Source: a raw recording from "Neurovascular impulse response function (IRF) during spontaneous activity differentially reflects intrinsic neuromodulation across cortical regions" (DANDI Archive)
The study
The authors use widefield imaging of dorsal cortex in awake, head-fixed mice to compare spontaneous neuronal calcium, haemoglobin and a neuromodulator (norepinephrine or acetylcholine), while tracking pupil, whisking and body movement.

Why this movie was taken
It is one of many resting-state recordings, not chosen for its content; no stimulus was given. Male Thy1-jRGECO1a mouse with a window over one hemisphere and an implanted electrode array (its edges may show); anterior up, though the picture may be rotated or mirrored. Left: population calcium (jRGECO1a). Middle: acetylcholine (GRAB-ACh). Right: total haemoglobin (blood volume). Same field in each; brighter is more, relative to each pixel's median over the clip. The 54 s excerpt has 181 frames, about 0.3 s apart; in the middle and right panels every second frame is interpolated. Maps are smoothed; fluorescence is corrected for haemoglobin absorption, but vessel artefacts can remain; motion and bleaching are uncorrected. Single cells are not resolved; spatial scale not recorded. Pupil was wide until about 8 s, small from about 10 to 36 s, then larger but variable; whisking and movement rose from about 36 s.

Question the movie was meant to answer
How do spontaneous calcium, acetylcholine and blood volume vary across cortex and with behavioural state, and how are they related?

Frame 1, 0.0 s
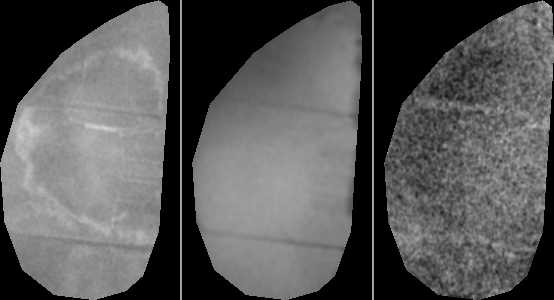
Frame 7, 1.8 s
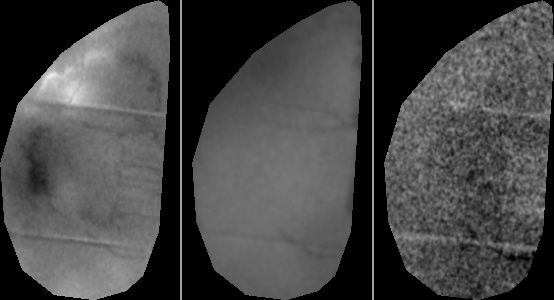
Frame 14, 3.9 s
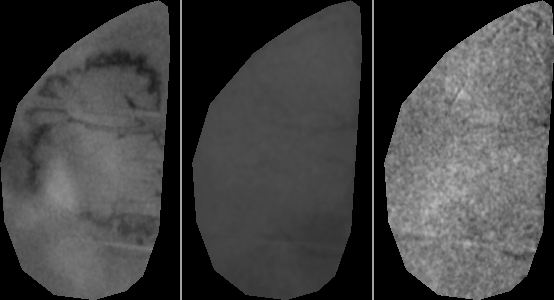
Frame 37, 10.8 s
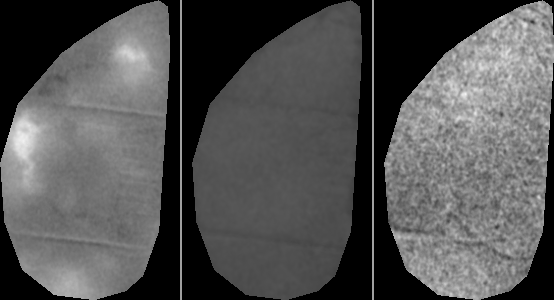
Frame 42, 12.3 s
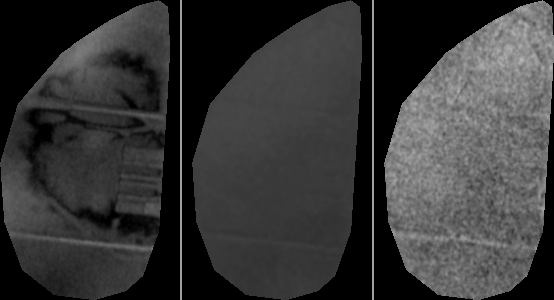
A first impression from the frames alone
The calcium-amplifying contour may be a line of equal raw brightness, produced by a detector gain crossover. Seen: one fixed, sharp, jagged curve appears only in jRGECO1a. It is bright when neighbouring calcium is up (0.0, 13.8, 42.0 s) and dark when it is down (4.5, 12.3, 30.6 s), segment by segment, and it widens into a dark area in the deepest anterior low (19.2 s). It does not resemble a vessel tree or known areal border. Established knowledge: some scientific cameras combine two gain ranges and can be non-linear near the hand-over intensity. Inference: pixels whose baseline lies at that intensity would give exaggerated fractional changes, tracing an isophote, with no delay and local sign. This explains the shape and channel specificity better than uneven expression. It would inflate some foci, including those at 16.8, 39.9 and 44.7 s. Camera model and raw counts are not given.

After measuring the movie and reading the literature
Glowing brain contour is probably a camera artefact
A jagged line that seems to amplify brain activity behaves like a place where recorded brightness crosses a fixed level: it shifts sideways when the signal rises or falls in all 38 places measured, and lies on different tissue in one other recording of the same mouse.

What could not be tested comes first: raw counts, exposure settings and the camera used in this session are unavailable, so the cause is inferred.

A jagged curve around the front, side and back of the cortex swings more strongly than its surroundings in the calcium panel. If it were biology it would be a strip of hyper-responsive cortex. The measurements argue that it is not.

The observation holds. Cortex on either side follows its neighbourhood one to one, while the strip responds 1.5 to 1.9 times as much, without delay. In this movie it appears in calcium, not acetylcholine.

The line is not quite fixed, and this decides the question. When calcium is high the excess sits on the outer flank; when low, on the inner flank, in 38 of 38 sectors, by a median 4.4 pixels. Tissue simulated with fixed extra gain and realistic activity gradients gave at most 1.7. With a cruder reference, 2 of 38 sectors reversed slightly. Response curves are kinked, and the kink slides across the line, although laterally only positive thresholds could be fitted. Pixels of graded baseline brightness crossing one fixed level would do this. Loops along vessels and electrode edges fit the same rule (inference).

In the one other recording of this mouse, the arc lies 21 pixels from where tissue would have carried it; registration was moderate, correlation 0.51. Displaced lines recur there and in one hemisphere of another mouse, so in 2 of 5 other movies; three show none. The other mouse's norepinephrine panel has a similar loop, displaced in 3 of 3 segments.

The laboratory's system paper describes an Andor Zyla or Sona camera at 16 bits. Cameras of this type combine two gain ranges (established knowledge), making a hand-over the likely cause; another non-linearity remains possible. Saturation does not fit, because the bright side keeps a normal slope. That the interior is the bright side is itself inferred, and noise supports it only in part. Smoothing, median subtraction and excerpting are linear or excluded.

Up to 22% of mapped cortex has a slope above 1.3. Of three foci named as inflated, 44.7 s is in part, 39.9 s is not, and 16.8 s is too clipped to judge.

The source paper was not found. The nearest paper opened, PMC9188588, notes that camera non-linearities go uncorrected; no search returned a description of this contour. It is a useful warning about these recordings, not biology.

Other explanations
1. Fixed high gain from uneven expression or an areal border: predicts coincident up and down lines, fixed to tissue. Against: 38 of 38 sectors displaced, arc moved 21 px. For: the contour is nearly stationary within the clip. About 1%.
2. Real activity gradients across a fixed-gain strip: simulated with activity inpainted across the strip. With the cruder reference they can give up to 5.3 px in single sectors, but with the matched reference at most 1.7 px. About 1%.
3. Vessel or haemoglobin-correction residue: loops follow vessel edges inside, but the main curve matches no vessel in the HbT map. About 1%.
4. Saturation: predicts reduced slope on the bright side; it is 1.02-1.06. Under 1%.
5. Motion or focus edge: the contour is clear during the still 10-36 s and tracks calcium at 0.994. Under 1%.
6. Another intensity-dependent non-linearity (digitiser, firmware, undocumented processing): cannot be separated from gain hand-over without raw counts. About 15%.

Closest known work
Nearest opened: PMC9188588 (passages), sCMOS characterisation, which says its correction does not handle possible camera non-linearities. Same general concern; it does not show, in the passages read, a brightness contour in widefield dF/F.
PMC11177117 (passages opened): same laboratory and probable system; no such artefact in the passages read.
PMC12526854 (abstract only): signal-to-noise drops at the gain-switching point of multi-gain CMOS; same kind of hand-over, not biological imaging.
PMC6889274 (abstract only): pixel sensitivity differences, fixed per pixel, unlike the moving threshold here.
Left as new: only the documentation of this artefact in these recordings and its size in this movie.

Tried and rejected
- Profile scripts failing on missing values (one segment).
- Fixed-gain simulations giving 3.5-4.9 px and 3.3-5.4 px. Both seem to contradict the reading, but both carried the effect over from the data: unshuffled mean asymmetry in the first, activity estimated inside the strip in the second. Replaced by checks, whose inputs are free of this.
- Noise variance as a map of brightness: amplification raises noise inside the contour, and posterior cortex disagrees.
- Foci claim: low-gain against high-gain pixels gave 7.9 and 6.8% at 39.9 s (not inflated), 6.8 and 9.0% at 44.7 s (partly inflated), 10.7 and 9.8% at 16.8 s (clipped, undecided). So 1 of the 3 named foci is supported. The 34.5 s focus, not named, gave 7.2 and 11.0%. Position within the focus confounds these.
- Unpaired asymmetry is also common: 10.4% of this movie and 6.3% of a movie without contour, so asymmetry alone is not diagnostic.

